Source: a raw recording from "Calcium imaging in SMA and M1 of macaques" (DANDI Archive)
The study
The authors expressed the calcium indicator GCaMP6f by AAV, mainly in projection neurons, in deep layers of the supplementary motor area (SMA) or primary motor cortex (M1) of rhesus macaques. They imaged through an implanted gradient-index lens with a head-mounted one-photon miniscope while the awake animals rested or reached to touchscreen targets for reward.

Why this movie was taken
It is one of many recordings collected to compare these neurons' activity between rest and reaching, and to test for synchrony or repeating sequences. Here female macaque F, 5 years old, is at rest with no task or stimulus; the area is SMA. Left: raw fluorescence, mostly out-of-focus glow, fixed contrast. Right: same field as dF/F, band-passed to remove diffuse background, above each pixel's 25th percentile in the clip, black 0 to white +1.7% (asinh scale). GCaMP6f brightens as calcium rises with firing; fine speckle is noise, and tissue movement can outline vessels or steady spots. The excerpt, near the end of the recording, was placed around one randomly chosen event from the authors' table, so it may be uneventful. It runs 0 to 29.8 s in 150 frames, about 0.2 s apart (10 Hz, two raw frames averaged), pixels binned 4x4. No motion or bleaching correction; scale not recorded; orientation may be rotated or mirrored.

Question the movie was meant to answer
Do any SMA neurons show calcium changes while the animal rests, and if so where, when and with what relation to one another?

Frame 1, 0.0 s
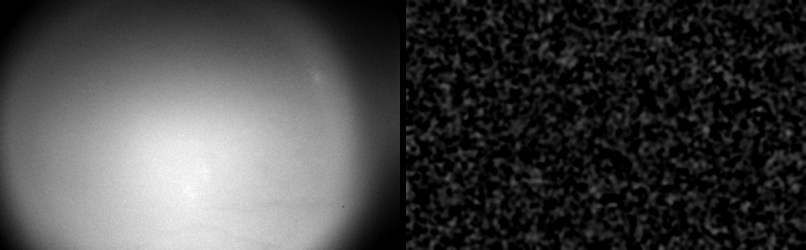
The deep-layer projection neurons of the SMA send the area's output to M1, other cortex, striatum, brainstem and spinal cord, and in other work their firing is linked to preparing and sequencing movements. Each spike opens voltage-gated calcium channels; calcium enters the soma, binds GCaMP6f and brightens it, then pumps and exchangers clear it. In other preparations the rise takes tens to hundreds of milliseconds and the decay several hundred milliseconds or more, so bursts register far better than isolated spikes, and steady firing may show little change. With the macaque at rest, the recording asks whether these neurons still fire spontaneously, and whether they do so singly or together.

At this moment no neuron shows a convincing calcium rise: the dF/F view holds only fine, scattered speckle, with no soma-sized spot clearly above it. The neurons are therefore either silent or firing too sparsely or steadily to detect. Resting GCaMP and out-of-focus neuropil probably supply most of the broad raw glow. A few small points stand out within it and near the lens margin, perhaps brightly expressing cells, but brightness alone does not show firing. Faint dark lines crossing the glow are probably blood vessels absorbing light.

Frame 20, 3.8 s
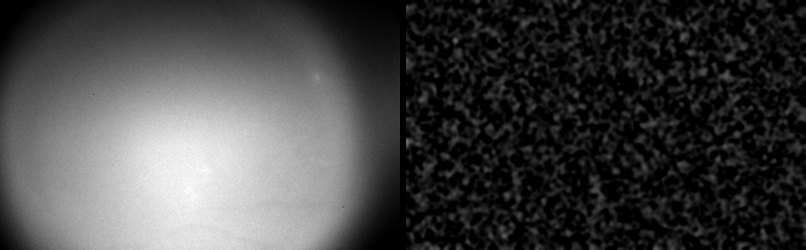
The SMA projection neurons stay quiet at detectable level through these first four seconds: no soma-sized spot in the dF/F view rises and then fades in place over successive moments, as a burst-driven GCaMP6f transient should. At about 2 s a few faint patches stand slightly above the speckle around the steady bright point near the lens margin, but they are irregular, barely exceed the noise and are gone by 2.6 s. A slight tissue shift at that bright point, or chance noise, explains them at least as well as a brief calcium rise, so I would not count them as firing.

That point and those in the central glow keep nearly the same raw brightness, which fits resting indicator in cells or processes without bursts. Isolated spikes or steady tonic firing could still be going on undetected, since they would add little to this diffuse background. So far there is no sign of synchronous activation across the field.

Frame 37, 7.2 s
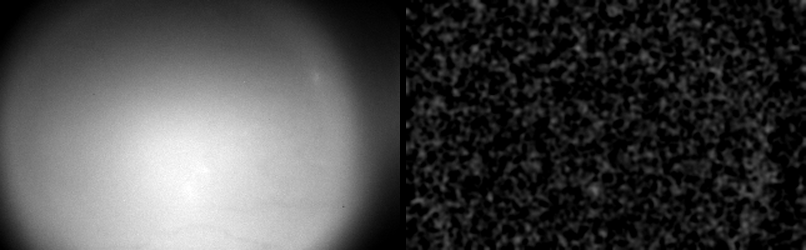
One SMA neuron fires a short burst here, the first clear activity at rest in this clip. At 6.6 s a compact, soma-sized dF/F spot stands well above the speckle near the field's edge, in dim tissue away from the central glow. It was absent at 6.0 to 6.4 s, is still strong at 6.8 s and is only a faint trace by 7.2 s. This fast rise and fading in place fit spikes opening calcium channels, followed by clearance and GCaMP6f unbinding. The number of spikes cannot be read from this.

Just before it, at 6.2 to 6.4 s, a weaker compact spot appears and goes at a different place on the same edge, four to five spot-widths away. It is probably a second edge neuron with a smaller burst, since a neuron fires at that place in another resting recording of this field. It leads the first by about 0.4 s, but one such pairing does not show coupling.

By 7.2 s a weak, broad band follows the lens margin, and a faint spot lies over the steady bright points in the central glow. Slight tissue movement probably explains both, though a small calcium rise at the central spot cannot be excluded. The margin band is absent at 6.6 s, so movement is an unlikely cause of the first neuron's transient.

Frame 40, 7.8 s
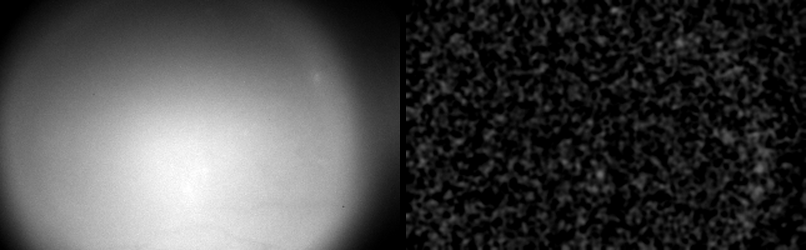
No SMA neuron adds a clear burst in this interval, and the cell that probably fired at 6.6 s does not visibly fire again. Its transient therefore looks like an isolated event so far, not the start of a train or of recruitment of neighbours.

The central patch stays weakly raised from 7.2 to 7.8 s, but its brightest point wanders and it never builds to a peak and decays in place as one soma should. Over the same period the broad band along the lens margin waxes and wanes, with small brighter points forming within it by 7.8 s. A slow tissue or focus shift, perhaps from breathing or pulsation, probably lifts both. Weak calcium entry in cells or neuropil near the centre remains possible, but their concurrence is poor evidence for synchronous firing. A few specks elsewhere at 7.8 s barely exceed noise and need to persist before they count as activity.

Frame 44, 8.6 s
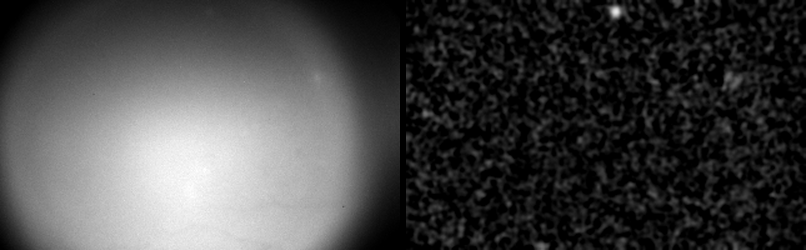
An SMA neuron in the dim tissue near the field's edge starts a strong calcium rise, the clearest activity so far. A faint compact dF/F spot appears at 8.4 s and is far above the speckle in the same place at 8.6 s. Such a steep climb over about 0.2 to 0.4 s suggests a short burst, with calcium entering faster than it can be cleared. Its place matches the cell that fired at 6.6 s, so the same neuron is firing again about 2 s later. A faint speck there at 7.8 s may be the tail of its first transient or a few spikes.

The central patch and margin band have largely faded, as expected of movement. A ragged patch begins to rise at 8.6 s beside the steady margin point, about one spot-width outside it. The tissue shifts by a fraction of a display pixel at the same moment, so movement may contribute. However, in another resting recording of this field a neuron fires at just this place, so calcium entry in a cell here is at least as likely.

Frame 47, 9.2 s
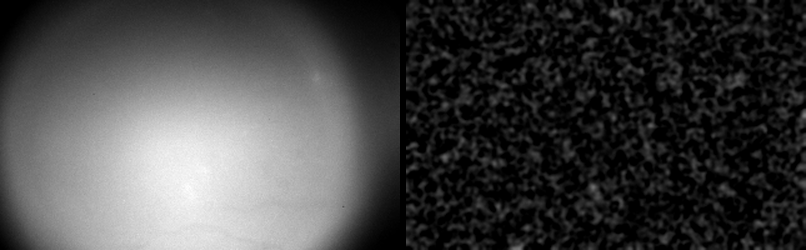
The SMA neuron near the field's edge stops its burst and begins clearing its calcium. Its compact dF/F spot is strongest at 8.6 s, still bright but smaller at 8.8 s, weaker at 9.0 s and about a third of its peak in the raw signal at 9.2 s, in essentially the same place. A rise completed by about 8.6 s and a steep fall over the next half second fit brief spiking followed by extrusion, buffering and GCaMP6f unbinding, with no sign of sustained firing.

A second neuron, just outside the steady margin point, probably fires too. Its patch is brightest at 8.8 to 9.0 s, slightly after the edge neuron's peak, then fades by 9.2 s. The steady point itself does not brighten, and the patch outlasts the small tissue shift at 8.6 s, though its ragged outline suggests a blurred or slightly moving cell. The two transients overlap, but a single near-coincidence is no evidence of recruitment. A small spot at the opposite field edge slides sideways between frames, which favours movement over firing. No synchronous population burst appears.

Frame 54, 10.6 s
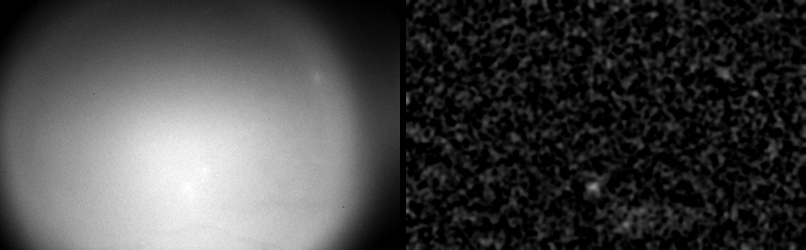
An SMA cell at the steady bright point in the central glow probably raises its calcium here. Its compact dF/F signal emerges at 9.4 s, is clear at 9.6 s and is still present at 10.6 s, always at the same point. Repeated spiking could renew calcium as fast as it is cleared, unlike the edge neuron's brief transient. The case is not secure: the spot alternates between elongated and compact and dips at 10.4 s, so pulsation or focus shift of a bright cell may contribute. Against movement alone, the steady margin point and the other central bright point show little matching change.

The edge neuron's site keeps a small spot at 9.4 and 9.6 s and sinks towards noise over the following second. This is the slow tail of its 8.6 s transient, perhaps prolonged by a few further spikes. The overlap is no evidence of synchrony. A diffuse patch near the vessels at 10.4 to 10.6 s appears as the tissue shifts by about half a display pixel, so movement is likelier than neuronal recruitment there.

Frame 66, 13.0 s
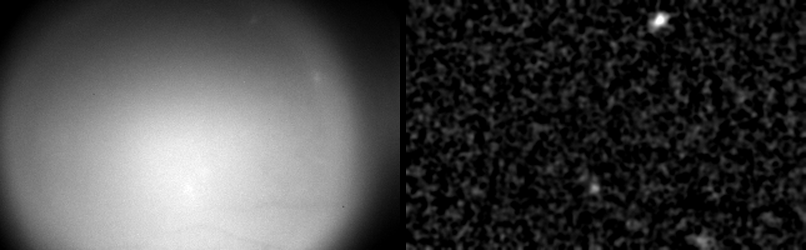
A third SMA neuron in the dim edge tissue fires, with the strongest calcium rise so far. It lies three to four spot-widths along the edge from the cell active at 6.6 and 8.6 s, whose own site stays quiet, and about one and a half from the second edge cell. A small dF/F spot here at 11.4 s, much weaker by 11.8 s, probably marks a few spikes. The site is quiet at 12.2 and 12.4 s, is clear at 12.6 s and is far brighter by 12.8 to 13.0 s, when a faint point also appears in the raw view. Calcium builds over about 0.4 to 0.6 s, so this is probably a longer or denser burst than the one at 8.6 s. Neighbouring projection neurons thus fire at separate times at rest.

The cell at the central bright point weakens from 11.4 to 12.8 s and is compact again at 13.0 s. That could be renewed spiking alongside the edge neuron, but one weak overlap does not show coupling. The diffuse patch near the vessels wanes by 12.6 s. Another patch, near the lower margin, is raised at 12.8 and 13.0 s; a brief calcium rise or a tissue shift could explain it.

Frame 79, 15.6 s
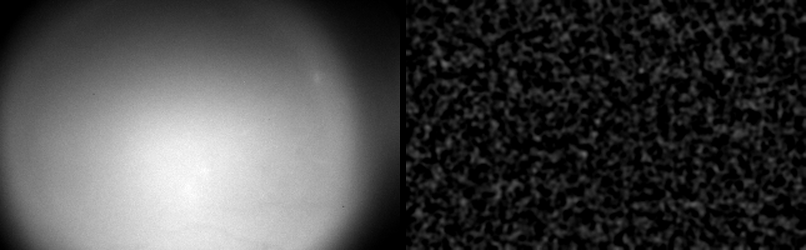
The third edge neuron ends its burst and clears its calcium. Its dF/F spot is brightest at 13.0 s, still strong at 13.4 and 13.8 s, smaller at 14.4 s, weak at 14.8 s and close to noise by 15.2 to 15.6 s. The raw signal falls with a time constant of about 1.6 s, slower than the roughly 1 s of the first edge neuron after 8.6 s. These are two different cells, so the slower fall may reflect a larger calcium load, different buffering or indicator level, or a few late spikes. The steady decline without a second peak argues against another strong burst, and the first edge neuron stays silent throughout.

The central cell stays compact at 13.4 s, weakens by 13.8 s and is gone by 14.4 s, before the edge neuron. Their overlap may reflect coincident firing, but the different time courses give no evidence of coupling. The lower-margin patch is gone by 13.4 s, and a diffuse patch elsewhere at that moment does not persist, so neither suggests recruitment. By 15.6 s no neuron is convincingly active.

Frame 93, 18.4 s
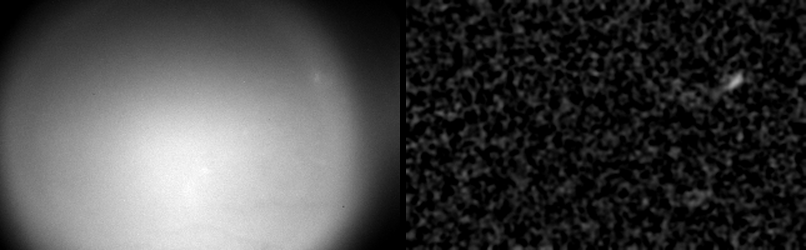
The SMA neurons are quiet from 15.6 to 17.8 s: none of the edge neurons bursts again, and the central cell shows no clear dF/F signal. Activity then reappears elsewhere in the field.

At 18.0 s a neuron near the vessels probably fires a short burst. Its blurred, soma-sized signal with a brighter core rises within about 0.2 s, then weakens in place at 18.2 and 18.4 s, as calcium clearance would produce; the blur suggests a cell a little out of focus. At 18.2 s the neuron just outside the steady margin point begins to brighten and it is strong by 18.4 s, in the same place as the patch at 8.8 s. The steady point itself does not change and the tissue hardly shifts, so a second burst of that neuron is the likelier reading than movement, despite the elongated outline. In another resting recording of this field, neurons fire at both places.

The margin-side cell follows the vessel-side cell by about 0.2 to 0.4 s. A single succession like this could be chance and does not show activity passing from one to the other.

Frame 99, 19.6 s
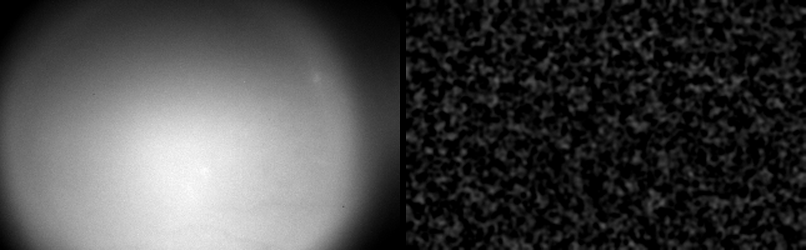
The neuron beside the steady margin point clears its calcium, and the field falls back to detectable silence. Its dF/F signal fades from 18.4 s to a trace by 19.0 to 19.2 s and is lost in noise by 19.4 s. The raw signal falls with a time constant of about 0.7 s, as expected after a short burst. Its outline changes from elongated to ragged to roughly triangular as it dims, which noise or slight tissue movement could cause. The steady point beside it keeps the same brightness throughout, which argues against a simple shift of that bright spot.

The vessel-side neuron has sunk to noise by 18.6 s, so its transient was the briefer of the two. The edge neurons and the central cell stay at noise level, although isolated spikes would be missed. Different neurons taking brief, separate turns, with uneven pauses between, fit sparse and irregular firing at rest, and no cell follows these two in a way that suggests recruitment or synchrony.

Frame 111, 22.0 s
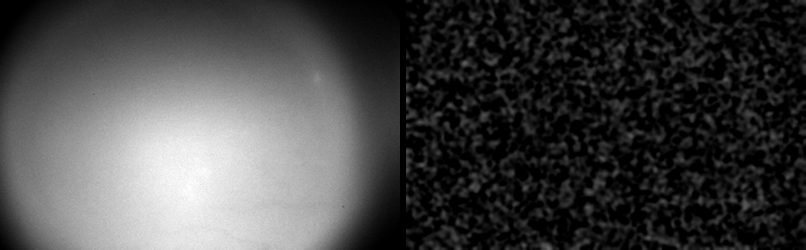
The SMA neurons stay silent at detectable level from 19.6 to 22.0 s. No soma-sized dF/F spot rises and fades in place: the few brighter specks, such as those at 20.0 and 20.4 s, do not persist at the next sampled moment. The first edge neuron has now been without a burst for about 13 s and the third for about 9 s, longer than the 2 s between the first cell's two bursts, so their firing is irregular rather than rhythmic. Their input may have weakened, or they may still be firing isolated spikes too sparse to register.

The central and margin bright points remain visible in the raw view without a matching dF/F rise, consistent with resting indicator. By 22.0 s a faint streak appears along the lower margin; its elongated shape suggests slight tissue or vessel movement rather than a firing soma. Shared silence like this does not by itself show coordination between cells.

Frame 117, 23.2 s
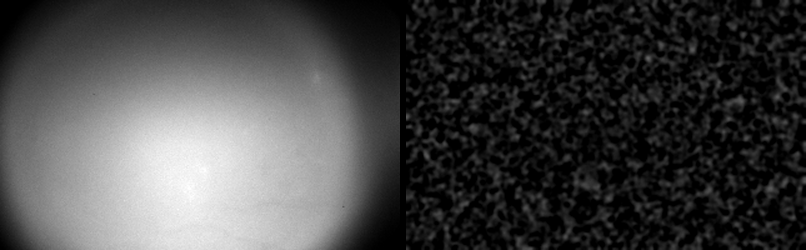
The SMA neurons remain silent at detectable level from 22.0 to 23.2 s. No soma-sized dF/F spot rises and fades in place: the small specks at 22.4 and 23.0 s are each gone by the next sampled moment, too fast for a clear GCaMP6f transient and no larger than the noise. The edge, vessel-side and margin-side neurons are all at baseline together, though isolated spikes could still be missed.

At 23.2 s a faint, smooth patch appears close to the central bright points, where a cell probably raised its calcium earlier. It could be the start of weak calcium entry, but it is barely above the speckle and seen only once. A small focus shift is equally plausible. The lower-margin streak has not persisted, and nothing suggests coordinated firing.

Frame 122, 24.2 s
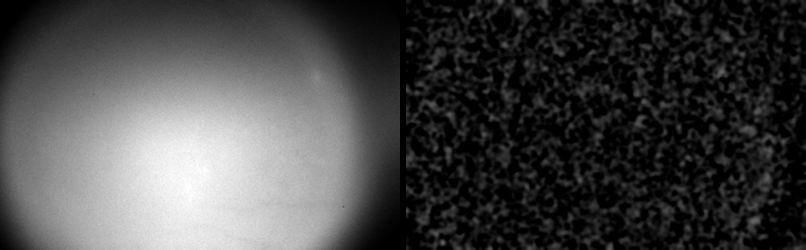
The SMA neurons stay silent at detectable level from 23.2 to 24.2 s, with every cell that fired earlier still at baseline. The faint patch near the central bright points is gone by 23.4 s. A GCaMP6f rise from a real burst would normally outlast 0.2 s, so that patch was probably noise or a brief focus shift rather than the start of firing.

At 24.2 s a weak, patchy dF/F band appears along the lens margin, with a darker strip just outside it. Neurons bursting together would be expected to brighten as separate soma-sized spots, not trace the edge of the lens view. The tissue or lens image has probably shifted slightly against the steep brightness gradient there, as suspected for the similar band at 7.2 s; the steady margin point also looks more smeared in the raw view. A weak local neuropil signal cannot be excluded, but the band is no evidence of synchronous firing.

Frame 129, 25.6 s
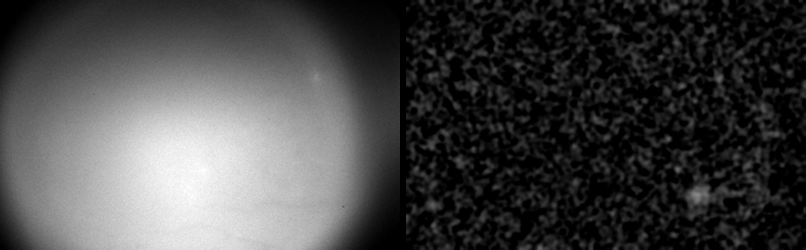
The SMA neuron close to the vessels begins another short burst at the end of this interval. Its soma-sized dF/F spot is absent at 25.4 s and clearly above the speckle at 25.6 s, so calcium has risen within about 0.2 s, as fast spiking could produce. The slightly blurred outline suggests a cell a little out of focus. It is at the same place as the transient at 18.0 s, so one neuron is probably firing again after about 7.5 s. The diffuse patch at 10.4 s was several spot-widths away and does not belong to this cell. A neuron also fires at this place in another resting recording of the field.

The lens-margin band strengthens from 24.4 to 25.2 s, with a weaker rise at the opposite margin, then largely fades by 25.6 s. Signal around the rim fits focus or tissue movement rather than joint firing. The new spot emerges as this settles, which also favours calcium over movement. The edge neurons show no clear burst, so this is no synchrony.

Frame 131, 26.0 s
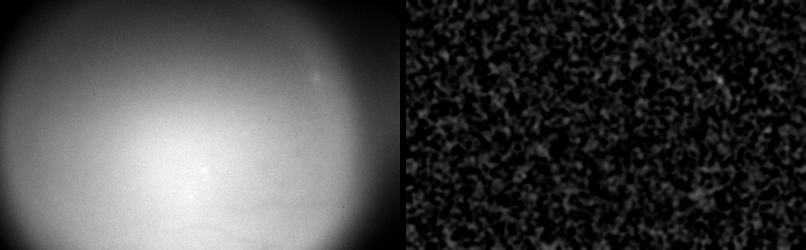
The SMA neuron near the vessels ends its short burst and begins clearing its calcium. Its soma-sized dF/F spot stays about as bright at 25.8 s as at 25.6 s, then is faint in the same place by 26.0 s. In the raw signal it is still at a little over half its peak then, so the fall is less abrupt than the display suggests. A rise and fall in place fit a few spikes followed by calcium extrusion and GCaMP6f unbinding, so this looks like a small event, with no sign of continued firing.

The vessel lines beside it change contrast only slightly over these moments and the tissue near them hardly shifts, so a focus change is a poor explanation for the signal. It is weaker than the edge neurons' strongest transients but repeats the course of this cell's burst at 18.0 s.

A small patch on the inner side of the steady margin point at 25.8 s shrinks to a speck by 26.0 s. The margin point has shifted slightly inward, so this is more likely movement than recruitment. The edge neurons remain quiet, and nothing suggests synchrony.

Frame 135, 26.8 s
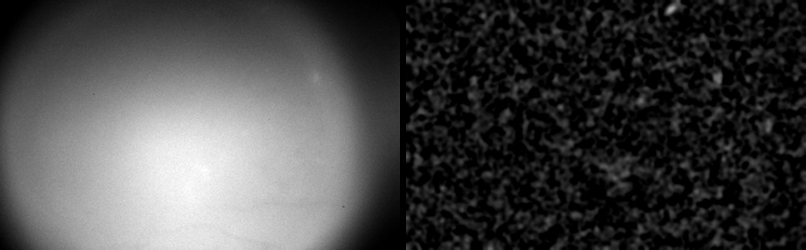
The SMA neuron near the vessels finishes clearing its small calcium load. Its dF/F trace lingers at 26.2 s and is near noise by 26.4 s, and this tail in place supports a brief burst over an abrupt focus shift.

The second edge neuron, the one seen weakly at 6.2 to 6.4 s, fires again. A compact spot at its place appears at 26.2 and 26.4 s, is nearly lost at 26.6 s and returns brighter at 26.8 s. It lies well away from the cell active at 6.6 and 8.6 s and just beyond the one active at 13.0 s, so this is neither of those neurons. The gap suggests a small burst followed by a larger one, although noise or slight movement of a cell so close to the field boundary could deepen it.

At 26.8 s a spot at the inner side of the steady margin point and a ragged patch near the central bright points rise with it. The tissue shifts by a third to half a display pixel at about this moment, so movement is likely at the margin point and may contribute at the centre.

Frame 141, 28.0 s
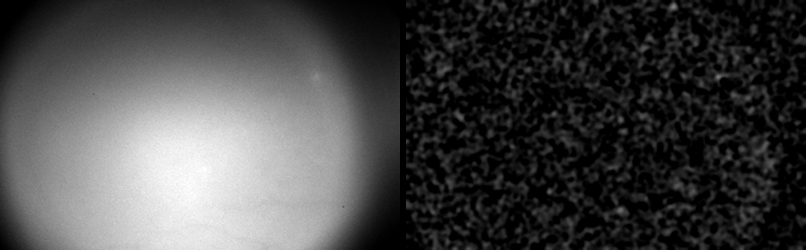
The second edge neuron completes a clear burst. Its dF/F spot is strongest at about 27.0 s, still bright at 27.2 s, weaker from 27.4 to 27.8 s and almost lost by 28.0 s, all in place. The raw signal falls with a time constant of about 1 s, which fits calcium clearance after a burst. The first and third edge neurons stay quiet.

Other sites brighten during this transient. The ragged central patch and a small spot inside the lens margin are up at 27.0 and 27.2 s, and a soma-sized patch near the vessels, to one side of the cell that fired at 25.6 s, peaks at 27.2 s. All are weak by 27.4 s and nearly lost by 27.6 s. Several cells may have fired within about 0.4 s, the best hint of coincidence so far. The tissue shifts just beforehand, and the dark flank at the margin point shows that its signal is movement. The shift persists to 28.0 s, however, while the other spots fade, so simple displacement does not explain them well. A small body movement could both shift the tissue and accompany firing, but synchrony remains unproven.

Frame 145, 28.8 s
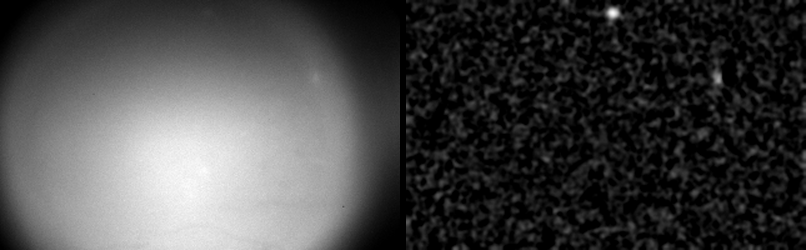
The first edge neuron, silent since its transient at 8.6 s, starts a strong burst at the end of this interval. Its site is near noise at 28.4 s, shows a faint patch at 28.6 s and holds a compact, bright dF/F spot at 28.8 s, with a faint matching point in the raw view. Such a steep rise fits rapid spiking, with calcium entering faster than it is cleared; its decay has yet to be seen.

This spot is at the place of the 6.6 and 8.6 s transients, four to five spot-widths along the edge from the neuron that fired at 27.0 s. That second neuron is still weakly raised at 28.6 s, with a slow tail or a few more spikes, so the two are active within about 2 s of each other. They also followed one another near 6.2 to 6.6 s, but the first fired at 8.6 s without the second, so no fixed order is shown.

The signal at the steady margin point strengthens unevenly from 28.2 s, but by 28.8 s it is narrow with a dark flank, as tissue shift would produce. It is poor evidence of joint firing.

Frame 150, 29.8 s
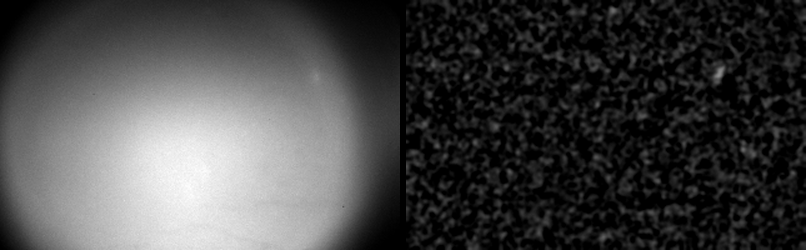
The first edge neuron ends its burst and clears its calcium. Its dF/F spot is brightest at 28.8 s, weaker at 29.0 s, faint by 29.2 to 29.4 s and only a trace by 29.6 to 29.8 s, all in place. The raw signal falls with a time constant of about 0.6 s, much as after the same cell's 6.6 s transient, so this again looks like a short burst.

The signal at the steady margin point does not follow it: it lingers to 29.4 s, becomes diffuse at 29.6 s and returns tilted at 29.8 s, its dark flank changing too. The margin point has moved slightly inward since about 25 s, so tissue shift remains likelier than firing.

Over the clip, then, at least five SMA neurons fire brief, separate bursts at rest: three in the dim edge tissue, one just outside the margin point and one near the vessels. The central cell and the brief spots near 13.0 and 27.2 s are less certain. Neither synchrony nor a repeating sequence is established in so short an excerpt.

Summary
SMA projection neurons send output to M1, other cortex, striatum, brainstem and spinal cord. Spikes admit calcium, which GCaMP6f reports until it is cleared, so bursts show better than isolated or steady spikes; in mouse cortex under typical imaging conditions, often fewer than 10% of single spikes were detected (PMC8060029).

At rest, detectable activity was sparse but came from several cells. In dim tissue near the field's edge, three separate neurons fired: the first at 6.6, 8.6 and 28.8 s; the second weakly at 6.2 s, then from 26.2 s with a peak near 27.0 s; the third weakly at 11.4 s and most strongly at 13.0 s. A neuron just outside the steady margin point fired at about 8.8 and 18.4 s, and one near the vessels at 18.0 and 25.6 s. Neurons fire at these same five places in another resting recording of this field.

A central cell probably raised its calcium from 9.4 to about 13.8 s. Brief spots near the lower margin at 13.0 s and at several places near 27.2 s are uncertain. The band along the lens rim and the late signal on the inner side of the margin point are movement.

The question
Yes. At least five SMA neurons show calcium changes at rest: compact signals rise within about 0.2 to 0.6 s and fade in place with time constants of roughly 0.6 to 1.6 s. No convincing transient appears from about 19.4 to 25.4 s.

Most transients are brief, irregularly spaced and taken by one or two cells at a time. Some fall close together: the first edge cell and the margin-side cell at 8.6 to 8.8 s, the vessel-side and margin-side cells at 18.0 to 18.4 s, and several sites at 27.0 to 27.2 s. But these cells also fire apart (the first edge cell at 28.8 s and the vessel-side cell at 25.6 s without the margin-side cell). Neither synchrony nor a repeating sequence is established, and undetected spikes could hide either.

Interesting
1. Several sites brighten at 27.0 to 27.2 s, just after the tissue shifts by a fraction of a display pixel. The shift persists while the spots fade, so displacement alone explains them poorly. A small spontaneous movement could have accompanied brief firing of several neurons; confidence is low. Body video or muscle recording, with motion-corrected traces, could test it.

2. The third edge neuron clears its 13.0 s transient with a time constant of about 1.6 s, against 0.6 to 1.0 s in the first. The difference is clear, but its cause is not: a larger calcium load, late spikes, or different buffering or indicator level in another cell could contribute. Comparing many events per cell, ideally with electrical recording, would separate these.

3. The second edge neuron fires shortly before the first near 6.2 to 6.6 s and again near 27.0 to 28.8 s, but the first also fires alone at 8.6 s and the lags differ. I am confident that the cells are distinct, but not that they are linked. Correlation against time-shuffled traces over the full recording could test it.

